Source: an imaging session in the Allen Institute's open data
# When a mouse stops working, inhibitory cells near the surface of visual cortex grow more active

Twenty-nine minutes into an hour of training, a mouse quit. It had been licking for water whenever a striped pattern changed, and then it never answered another change. The apparatus carried on, and about every two minutes it gave the mouse a free drop of water. That accident made a useful experiment: one switch from working to idling, then sixteen small jolts, all while 807 inhibitory neurons in primary visual cortex were being recorded.

The neurons went on reporting the stripes as well as ever. What changed was which of them were active. A group near the surface of the cortex became markedly more active in the idle mouse. Nearly every free drop quietened that group and roused a larger, mostly deeper one, pushing the circuit back toward its working pattern for about half a minute. The mouse drank every drop and still did not return to the task.

## The circuit and the task

Inhibitory neurons come in families with different targets. From other work, parvalbumin cells inhibit the cell bodies of excitatory neurons and somatostatin cells inhibit their dendrites. VIP cells mainly inhibit other inhibitory cells. The Lamp5 family, which includes neurogliaform cells, dominates layer 1, where feedback from other areas arrives. A shift of activity among these families is thought to change which inputs the cortex listens to.

In this eight-month-old male, inhibitory neurons of all families carried the calcium indicator jGCaMP8s. The families cannot be told apart here, so any cell-type name attached to a result is a guess. Eight planes, each 400 µm square, were imaged about 9.5 times a second at depths from 29 to 301 µm, roughly layers 1 to 3. "Upper" means the 263 cells at 29–109 µm, and "deep" the 254 cells at 262–301 µm. Activity is the percentage change in fluorescence from a cell's slowly moving baseline (ΔF/F).

The mouse was at an early stage of learning to detect changes. A grating flashed for 250 ms every 750 ms, repeating until it switched between vertical and horizontal. After five free drops to start it off, the mouse licked in time for 37 of 39 changes, but also for 35% of comparable repeats. It kept up 15 to 18 lick bouts a minute until it stopped, having received about 0.4 ml of water. Afterwards every eleventh change came with a free drop, and the mouse ignored all 162 others. It ran for only 5% of the hour.

## 1. Cells near the surface become more active when the mouse quits

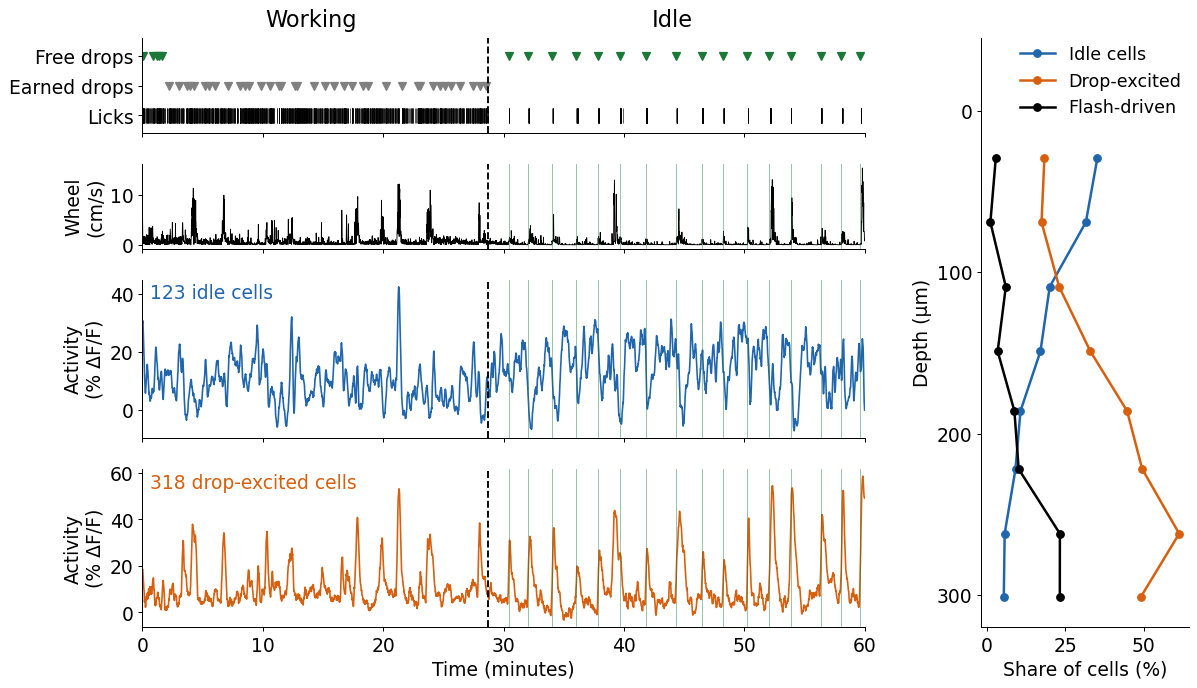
The figure shows the whole hour, with the depths of three partly overlapping groups of cells on the right. With running and the aftermath of drops set aside, 123 cells (15%) were reliably more active in the idle mouse and 36 were more active in the working mouse. Dividing the hour in ways unrelated to quitting gives about 20 in total. The 123, called idle cells here, rose from 9% to 20% ΔF/F in stretches of the session not used to pick them.

Idle cells thinned out steadily with depth. They made up 35% of the shallowest plane, 28% of upper cells and 6% of deep cells. The smaller group that preferred work lay mostly below 180 µm. The average over all cells moved only from 7% to 8%, so a bulk measurement would have missed most of this.

Fidgeting does not explain the rise, which remained nearly as large at matched wheel movement. Nor does a general brightening of the tissue. The raw fluorescence of upper idle cells rose 9%, against 2% for their neighbours and 1% for the surrounding mesh of axons and dendrites, the neuropil. Deep cells did brighten by about 6%, but gradually over the hour, whereas idle cells stepped up around the time the mouse quit.

Two results complicate the picture. First, premature licks postpone changes in this task, so gratings changed 1.5 times a minute during work and 5.7 times a minute afterwards. At similar times since a change, the gap between working and idling shrank by about a third. Second, idle cells were not a simple gauge of low arousal. During running they averaged 13%, above their working level, and their tallest peak in the figure came during a run.

One possible mechanism is a fall in acetylcholine, though it would not explain the rise during running. Bugeon and colleagues (Nature, 2022) found that some inhibitory subtypes in this area, including one kind of putative neurogliaform cell and a putative layer 1 VIP type, are most active in the least alert state. Subtypes with that preference express more inhibitory acetylcholine receptors. My guess is that many idle cells belong to the Lamp5 family, and that they damp feedback arriving in layer 1 when the animal has no use for it.

## 2. One free drop reverses the shift for half a minute

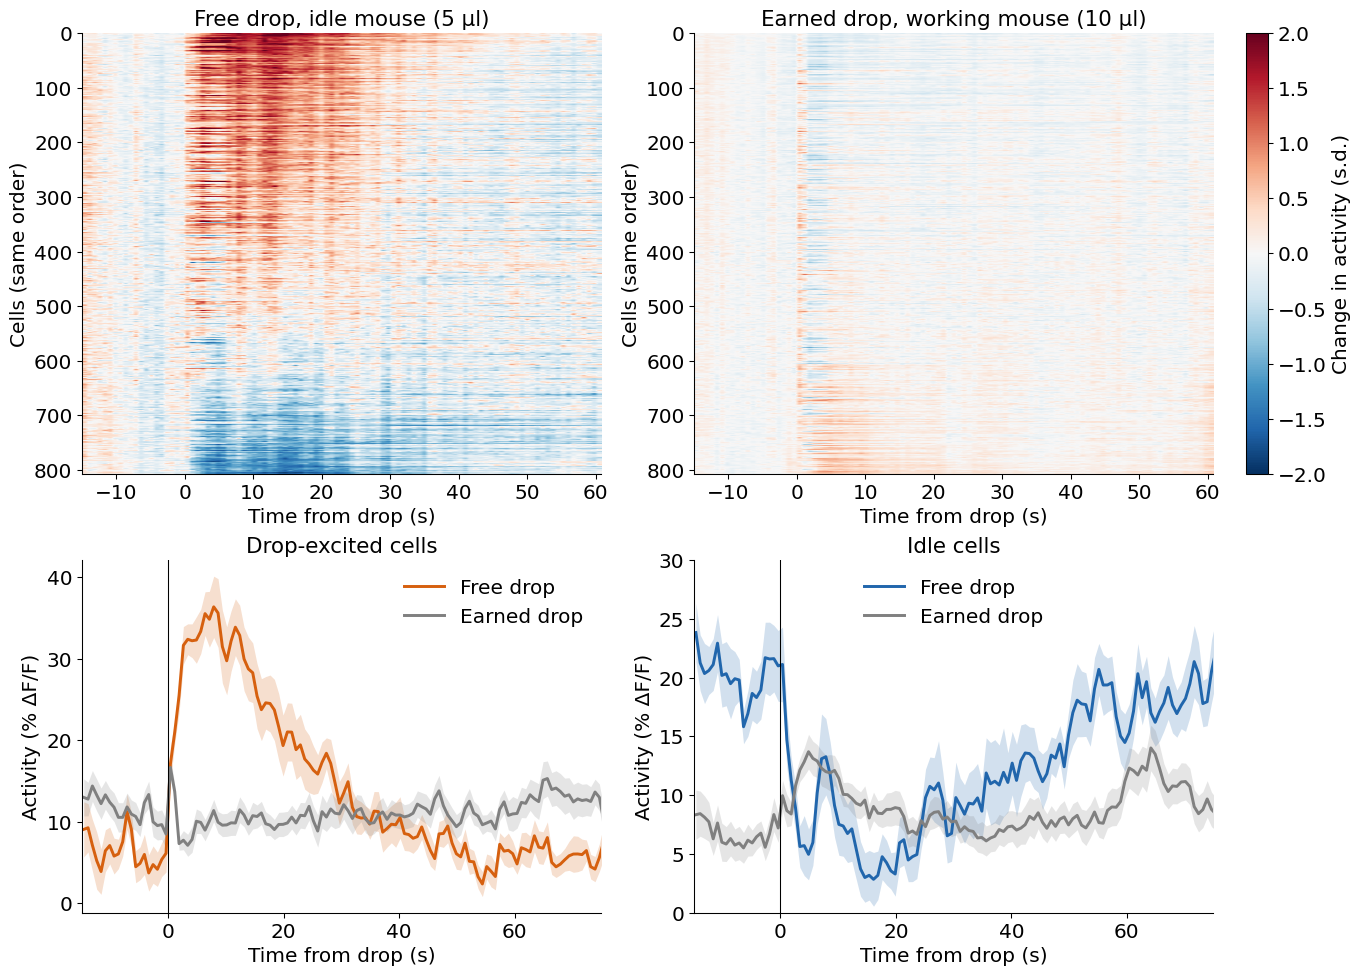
The upper panels show every cell, ranked by its response to a separate set of free drops. Between 5 and 30 seconds after a free drop, 318 cells (39%) were excited and 139 (17%) were suppressed. Ignored changes without water typically moved a few dozen cells by the same standard. The drop excited 56% of deep cells and suppressed 6%. Among upper cells it excited 20% and suppressed 30%. The surface did not go quiet as a whole: its average rose from 12% to 20% ΔF/F at 5 to 10 seconds before falling below its starting level, while the deep average rose from 7% to 24%.

The two sides ran on different clocks. Excited cells climbed from 6% to 34% ΔF/F, peaked at about 8 seconds and were halfway back by 21 seconds. Idle cells fell within 3 seconds, rebounded briefly, and reached their low of 3% at about 16 seconds, down from 20%. They took 40 seconds to recover halfway. They fell after 14 of the 15 drops that could be followed to the end, which slow drift in the recording could not produce. The exception came just after a run, when they were already low. Drinking itself was mostly over in about 5 seconds.

Across cells, the effect of a drop resembled the difference between working and idling, with a correlation of 0.76. The excited cells overshot their working level by a wide margin. The state was so widely shared that ten random cells could tell a recent drop from quiet idling 83% of the time, where chance is 50%.

Movement accounts for part of this. The mouse often shuffled or ran after drinking, and the early pattern closely resembled that of running (correlation 0.82). From drop to drop, the excitation tracked how much the wheel moved (rank correlation 0.88). After the six drops with no running, the overall response was half as large. Idle cells, however, were suppressed just as deeply.

The likely cause is a surge of arousal, in which neuromodulators excite some inhibitory cells and these in turn suppress others. Whatever its source, it did not restore the behaviour. Forty grating changes fell within 30 seconds of a free drop, and none drew a lick in response. This cortex can look alert while the animal declines to work.

## 3. An earned drop, twice the size, leaves little lasting trace

The 37 drops that the mouse earned were 10 µl, against 5 µl for free ones. They drew similar licking, about 15 licks against 14 in the first five seconds. An earned drop, with its grating change and lick, excited 29% of cells for the first second or so, and about 200 cells were modestly raised or lowered at 2 to 8 seconds. But between 5 and 30 seconds no more than 15 cells were altered, close to chance, compared with 457 after a free drop. The typical shift was one fifth as large.

Idle cells even moved the opposite way, rising from about 6% to 12% in the seconds after earned drops. The rise was larger when the previous grating had been repeated for longer (rank correlation 0.58), which could mean relief from adaptation. But a long run of repeats was also a long wait for water, and the wheel moved half as much while the mouse drank. Ignored changes, which followed shorter runs, produced no such rise. The cause remains open.

Reward is known to recruit VIP cells across the cortex, partly independently of arousal (Szadai and colleagues, eLife, 2022). The brief response here could include such a signal. The long one probably depends on the state in which the water finds the animal. An already alert circuit may have little room to move. Free drops were also less expected, and this session cannot separate surprise from waking up.

## 4. A small, deep group follows the flashes in every state

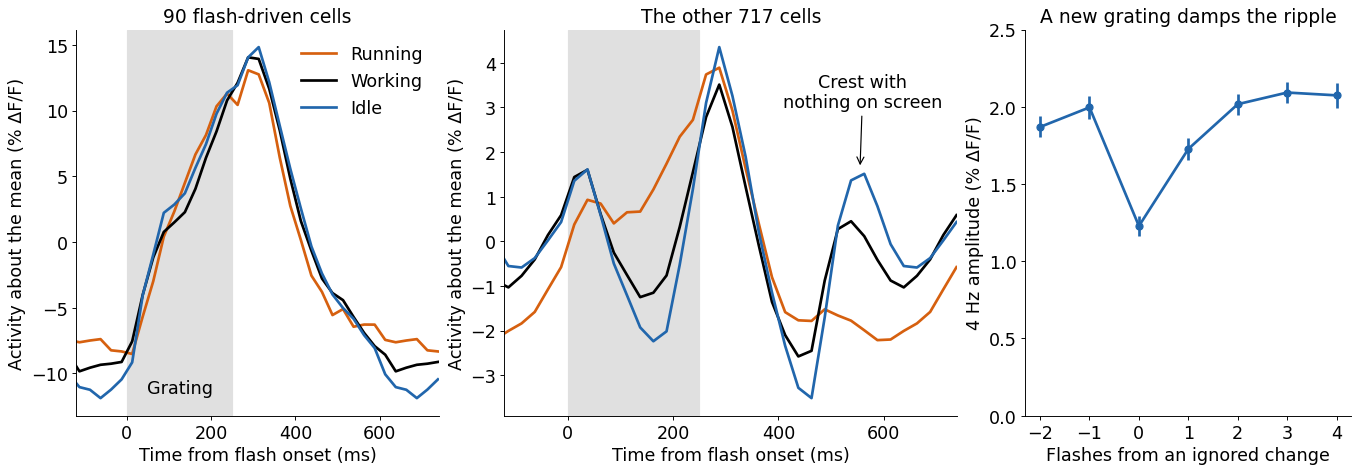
Only 90 cells (11%) were strongly driven by the average flash, as shown on the left. They made up 23% of deep cells and 3% of upper cells, and a looser threshold gave the same gradient. Their activity rose through the flash and peaked about 50 ms after it ended. Several of the strongest stepped up twice, when the grating appeared and again when it vanished.

Their swing per flash was 23% ΔF/F during work, 25% during idling and 20% during running. Free drops raised the overall level of 70 of these cells, so behavioural state mostly moved the floor beneath a steady visual response. Their depth and their response to a large grating would suit somatostatin or parvalbumin cells fed by local excitatory neurons.

When the flashes stopped at the end of the session, 89% of these cells fell. Upper cells jumped from about 30% to 69% ΔF/F with the mouse only shuffling, their highest sustained level of the recording. They may have been released from inhibition, and VIP cells are known to ramp up when an expected image is left out (Garrett and colleagues, eLife, 2020). But this happened once, in a mouse that had just drunk and run, and the pause before the first flash produced no such lasting level. Arousal could also account for it: one earlier run took upper cells to 61% while the flash-driven cells rose too.

## 5. The other cells ripple four times a second

The remaining 717 cells did something stranger, shown in the middle panel. For each flash their average activity crested three times, at about 40, 290 and 550 ms. The first crest began to build before the grating appeared. The third came in the middle of the blank interval, when nothing on the screen had changed for 300 ms. This 4 Hz ripple was small but widespread, detectable in the signals of 95% of all cells.

Its amplitude was 0.9% ΔF/F during running, 1.6% during work and 2.1% during idling. Running all but erased the third crest. A free drop cut the ripple from 2.0% to 1.5%. A new grating cut it from 2.0% to 1.2% even when the mouse ignored the change, and two repeats restored it. The ripple was about twice as large in deep cells as in the shallowest plane, and it crested there about 20 ms earlier.

Stray light from the screen cannot make a crest during the blank. The neuropil, however, rippled at least as strongly for its brightness, and its light mixes with that of the cell bodies. Subtracting it in full halved the ripple and left it in about 70% of cells. The rhythm belongs to the inhibitory network, but each cell's own share is uncertain.

Familiar gratings are known to evoke oscillations near 5 Hz in mouse visual cortex (Gao, Lim and Chubykin, Journal of Neuroscience, 2021). The ripple may be a relative. Against a true oscillator, the population showed no 4 Hz peak apart from the one locked to the flashes. The task also favours this frequency, because onset and offset are exactly 250 ms apart. The simplest reading is a damped echo. Each edge of the flash is followed by a trough about 170 to 200 ms later and then a rebound, and the next edge arrives in step. Arousal and a fresh stimulus both fill in the troughs.

## 6. The cells still register the changes that the mouse ignores

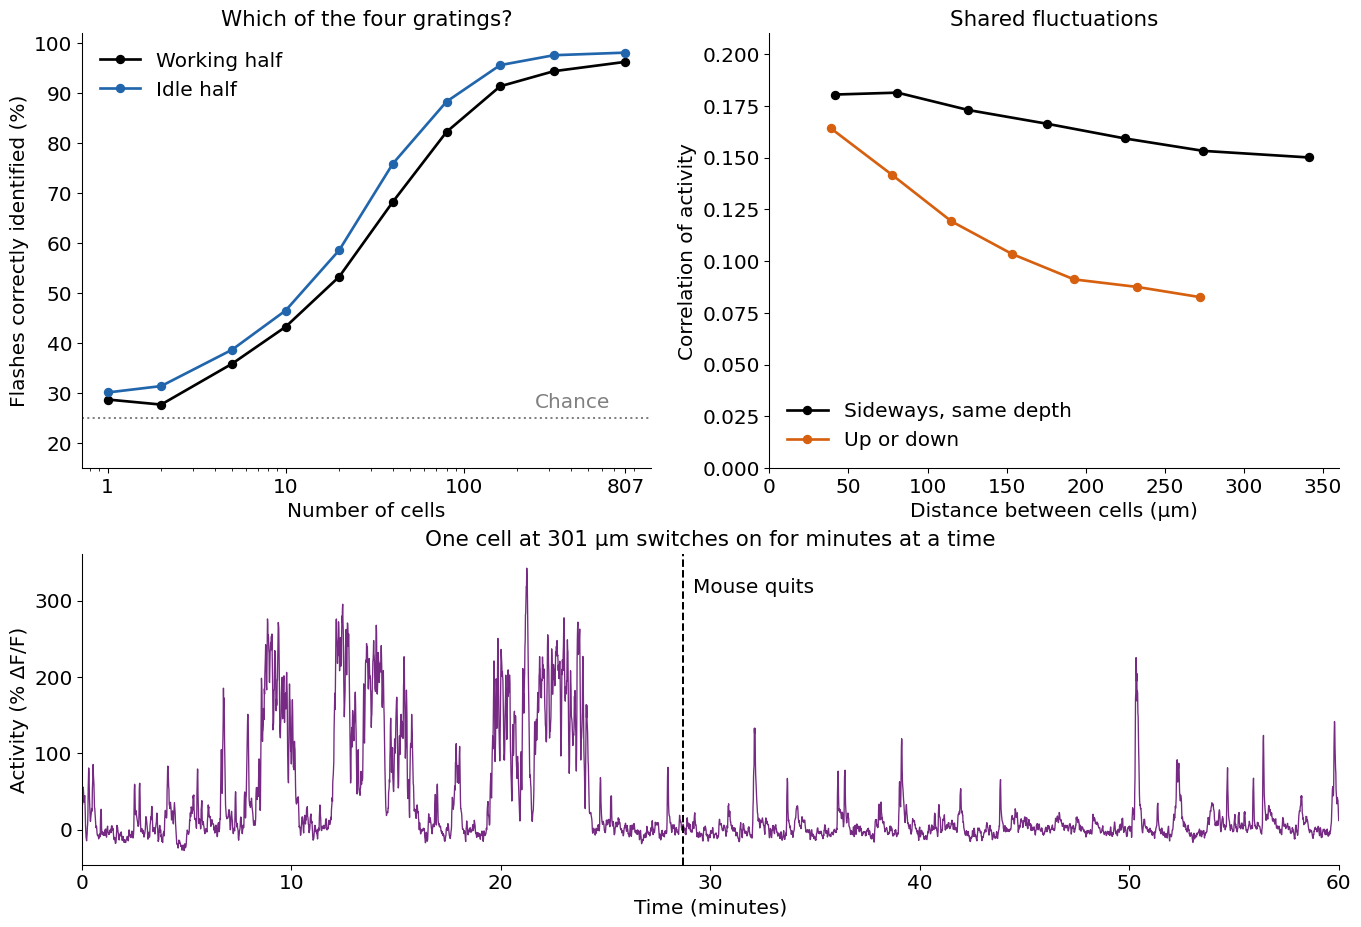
There were four gratings, two per orientation, and 46% of cells distinguished among them. On repeated flashes in the idle half, 20 random cells identified the grating 59% of the time, 80 cells 88%, and all cells 98%, where chance is 25%. Forty deep cells reached 85% and forty upper cells 66%. The neuropil as a whole also carried the information (93%), so it is not confined to cell bodies.

Quitting cost nothing. Accuracy was 96% in the working half and 98% in the idle half, and a readout learned during work was still 95% correct afterwards. Ignored changes excited 29% of cells more than the preceding repeat did, and the mean response was 6.0% ΔF/F against 2.6%. The whole population separated an ignored change from a repeat almost perfectly, scoring 0.98 on a scale where 0.5 is chance. Rewarded changes gave a somewhat larger response, 8.1%, but they came with movement and after longer runs of repeats.

The change signal probably arises because the pathways carrying the old grating have adapted and those carrying the new one have not. That requires no effort from the animal. The mouse's failure to respond most likely arose beyond this circuit.

Unexpectedly, 30% of cells distinguished two gratings of the same orientation, about as many as distinguished vertical from horizontal (28%). The paired gratings are rotated by 180 degrees, which presumably shifts the positions of the bars. Inhibitory cells are often thought to pool their neighbours indiscriminately. If the bars are wide, a whole neighbourhood sees mostly light or mostly dark, and pooling would preserve that difference. That is probably only part of the answer, because neighbours agreed on which of the pair they preferred barely more often than distant cells did.

## 7. Shared activity is organised in sheets

The slow fluctuations that remain once the grating is accounted for depended much more on depth than on sideways distance. Within a plane, the correlation between two cells fell only from 0.18 for close neighbours to 0.15 at about 340 µm. Vertically it fell from 0.16 at 40 µm to 0.09 at 190 µm. A cell had more in common with one across the field than with one 115 µm beneath it. Cells stacked in adjacent planes showed little sign of being the same neuron seen twice.

Upper idle cells were scattered among their neighbours without clustering, yet they moved together. Their correlation was 0.46 within 100 µm and still 0.42 beyond 250 µm. Grating preferences were far less shared, with a similarity of 0.07 among nearby cells and almost none beyond 300 µm.

This is what one would expect if a widespread signal reached the whole patch and each cell answered according to its type, with the mix of types changing by layer. Electrical coupling among cells of one type could add to it.

## 8. Two cells switch on for minutes

The oddest cell, at the bottom of the last figure, lay at 301 µm. It was near baseline most of the time but entered episodes lasting up to 155 seconds, during which it averaged about 165% ΔF/F. It was on for 33% of the working half and 1% of the idle half. Its episodes spanned all four gratings, the mouse ran for only a tenth of their duration, and the neuropil around the cell changed by just 2%. The last long episode ended four and a half minutes before the mouse quit.

Its best match among all the other cells, at 222 µm and 375 µm away sideways, shared some of these episodes (correlation 0.57), mostly while one particular grating was showing. Both cells were also excited by free drops, and they reached about 300% and 200% when the flashes ended. That argues against injury, and suggests cells that arousal excites and gratings normally hold down. The pair may follow something unmeasured, such as gaze or posture, or a slow internal state that divides the working period further.

## What remains open

All of this comes from one mouse that quit once, so idling cannot be separated from satiety or the end of licking. Arousal was inferred from the wheel and the licks without a pupil measurement. The firmest result is the repeated one: a drop given to an idle animal suppresses one mostly superficial group of inhibitory cells and excites a larger, mostly deeper one, and the circuit takes most of a minute to settle back. Molecular identification of these same cells would test the main guess, that the idle cells are largely one family of layer 1 and upper layer 2 neurons.

